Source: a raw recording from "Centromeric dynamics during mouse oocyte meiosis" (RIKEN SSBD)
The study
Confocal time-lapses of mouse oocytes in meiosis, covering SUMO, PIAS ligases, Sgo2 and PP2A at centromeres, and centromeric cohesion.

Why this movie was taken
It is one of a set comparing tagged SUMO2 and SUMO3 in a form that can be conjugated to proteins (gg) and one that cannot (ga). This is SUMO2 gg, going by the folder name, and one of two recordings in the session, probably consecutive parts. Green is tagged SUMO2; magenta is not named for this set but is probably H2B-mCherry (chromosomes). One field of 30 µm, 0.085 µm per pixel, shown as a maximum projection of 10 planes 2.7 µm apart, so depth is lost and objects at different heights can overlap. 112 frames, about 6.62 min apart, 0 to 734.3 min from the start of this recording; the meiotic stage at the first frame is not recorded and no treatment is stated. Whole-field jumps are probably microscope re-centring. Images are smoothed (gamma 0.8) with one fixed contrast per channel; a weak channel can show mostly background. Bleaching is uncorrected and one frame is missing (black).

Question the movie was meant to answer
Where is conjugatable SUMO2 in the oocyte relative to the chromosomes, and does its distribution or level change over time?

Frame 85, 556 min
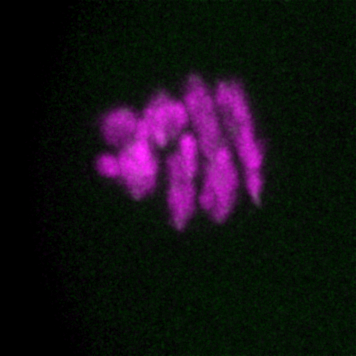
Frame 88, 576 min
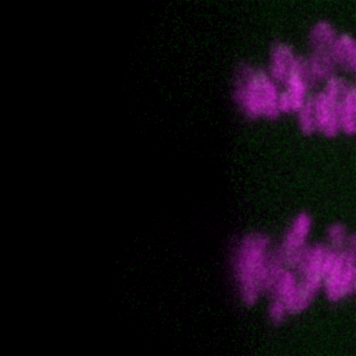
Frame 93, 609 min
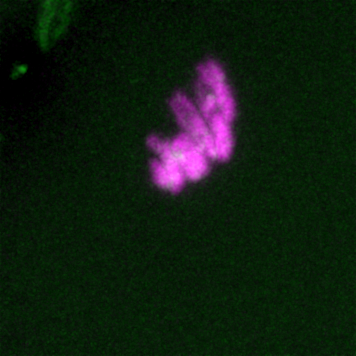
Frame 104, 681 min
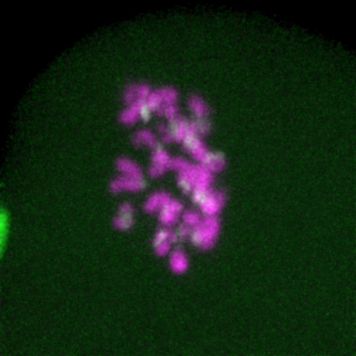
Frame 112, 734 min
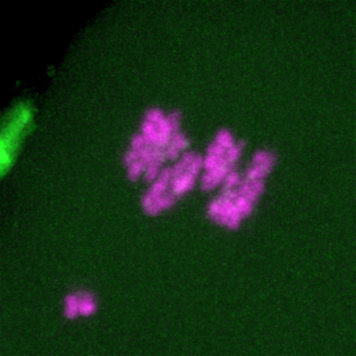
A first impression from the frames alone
Chromosomal SUMO2 is lost even from the dyad that has not aligned. Seen: pale SUMO2 foci remain on many dyads at 681-688 min and fade by 734 min, while cytoplasmic SUMO2 keeps rising. The two-lobed dyad about 10 µm from the band at 734 min shows no clear focus either, nor does the isolated lower dyad at 708 min. Inference: if attachment or tension at each kinetochore removed SUMO2, the stray dyad should keep it. Oocyte-wide timing, such as cell-cycle-dependent SENP activity or falling ligase activity, would fit better. This qualifies the earlier idea that loss follows biorientation. It rests on one or two chromosomes, and the coarse z-spacing could miss a focus.

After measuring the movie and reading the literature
SUMO2 spots fade even on an unaligned chromosome
In one mouse egg filmed after its first division, the SUMO2 spots on the chromosomes faded over about an hour, and three of three chromosomes lying away from the main group lost most of their signal before joining it, so reaching the group is not what removes SUMO2.

The tests that would settle this, a kinetochore or microtubule marker and nocodazole after polar body extrusion, are absent from these files. So the cause of the loss is untested.

Tagged SUMO2 accumulates on the retained chromosomes after anaphase I (around frame 87), forms spots, and then fades. In L23 the chromosomal signal relative to red falls from 0.264 to 0.059 between frames 102 and 112, while cytoplasmic SUMO2 rises and red does not fall, so bleaching is not the reason. The same set-wide fade occurs in L21, so in 2 of 2 oocytes that can show it.

The question is whether each chromosome loses SUMO2 because it joins the band. In L23, 3 of 3 dyads lying off the band had fallen to 0.033 or less by their last measured off-band frame. The farthest came from a pair with clear spots at frame 106 and ended at 0.021-0.022 at 8-10 µm from the rest, with a peak close to what empty cytoplasm gives. Its mean is still above cytoplasm, and its identity was linked by eye across stage jumps and one frame almost out of the field. In L21 the off-band dyad was dim at frame 90, but the band was nearly at background too and no earlier spot could be traced to that dyad, so this adds little.

Several results limit the claim. One upper dyad kept band-level signal at frame 109, and another lower dyad was near it at 107. The far dyad reads below the band, but overlap in the projection can brighten clustered chromosomes: in L21 at frames 40-50 clustered bivalents read more than twice isolated ones. I therefore do not claim that it lost SUMO2 first. L21's open ring at half-loss may be a plate seen end-on. Half-loss comes 119 and 99 min after anaphase I, but the peak differs more, 99 and 53 min, which argues against a strict timer. In meiosis I, isolated bivalents lose early SUMO2 in 2 of 3 oocytes measured.

Reaching the band is thus not required for loss in this oocyte. Biorientation is probably not required either, but attachment to one pole remains possible, since the far dyad later moves back towards the band.

The likely source, Ding and colleagues 2018, could not be read and probably shows the rise and fall. The nearest paper opened reports tension-linked loss of Sgo1 SUMOylation in yeast. What is left as new is the comparison with off-band dyads.

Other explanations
1. Biorientation or tension removes SUMO2 from each chromosome. For: the fade overlaps meiosis II plate formation, and yeast Sgo1 SUMOylation drops under tension (PMC8094117). Against: 3 of 3 off-band dyads in L23 fade. L21's open ring at half-loss cannot count as unaligned for certain, as it may be a plate or belt seen end-on. About 20%.
2. Any attachment, or a pull from one pole, removes it. For: the far dyad was low early and later moves back towards the band. Against: top2 keeps band-level signal at 109 while off the band. Not excluded; about 25%.
3. A focus missed between planes 2.7 µm apart. Against: red of the far dyad stays bright (116-136) and green is low in five frames. About 10% for the far dyad; it cannot explain the set-wide fall.
4. Projection crowding brightens the band, so the far dyad only seems dimmer. For: in L21 frames 40-50 isolated bivalents read 0.009-0.016 and clustered ones 0.033-0.039, and peaks are mostly higher in clusters. Against: early frames show little difference and L23 frame 50 the reverse. Not excluded, so I do not claim that the far dyad loses SUMO2 before the band.
5. Bleaching or rising background. Cytoplasm rises by about 10 units while peaks fall by tens. Rejected.

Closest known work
Nearest opened: PMC8094117 (keyword passages). Yeast Sgo1 SUMOylation peaks in prometaphase and is greatly reduced under tension compared with nocodazole. Same question; there one substrate with a tension test, here total tagged SUMO2 without one. What is left as new is only that mouse dyads off the band lose chromosomal SUMO2. It does not contradict yeast, since Sgo2 SUMOylation was not measured.
PMC8013787 (keyword passages): cohesin deprotection at meiosis II needs APC/C, not tension; similar logic, no SUMO passage returned.
PMC12436617 (keyword passages): cites Ding 2018 for SUMO and PIAS after anaphase I; no SUMO timing per chromosome in the passages read.
PMC6138424 (keyword passages): C. elegans oocyte ring complexes disassemble through ULP-1 once E2/E3 leave in early anaphase; different stage and structure.
PMC11496499 (keyword passages): SUMO-2/3 with Aurora B in mouse oocytes by stage; no aligned against unaligned comparison in the passages read.
PMC4616058 (abstract only): SENP3 on mouse oocyte spindles.
PMC8629431 (opened): no match for SUMO.

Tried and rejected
Bleaching, chromatin loss and rising background. Frame percentiles were contaminated by the bright polar body, so it was masked; L21 frames 85-87 have it beside the dyads and are unreliable, but the fall is clear across 84 (0.116) and 88 (0.041). Null patches in cytoplasm and same-shaped band patches were used for single dyads; the same measure finds the visible foci at 105-106. Band patches overlap, so ranks are descriptive, not p values. Dropped after checking: that the far dyad loses SUMO2 before the band (crowding, and top2 at 109); that L21 confirms the stray result; that no plate exists at half-loss in L21; that meiosis I repeats it in every oocyte.
Could processing produce it? Smoothing, gamma 0.8 and maximum projection distort ratios and halves, and a rising projected background hides weak foci. By my estimate, gamma lowers contrast by about 6% over this rise in background, too little for the fall. Contrast is set per movie, so ratios are compared within movies only.

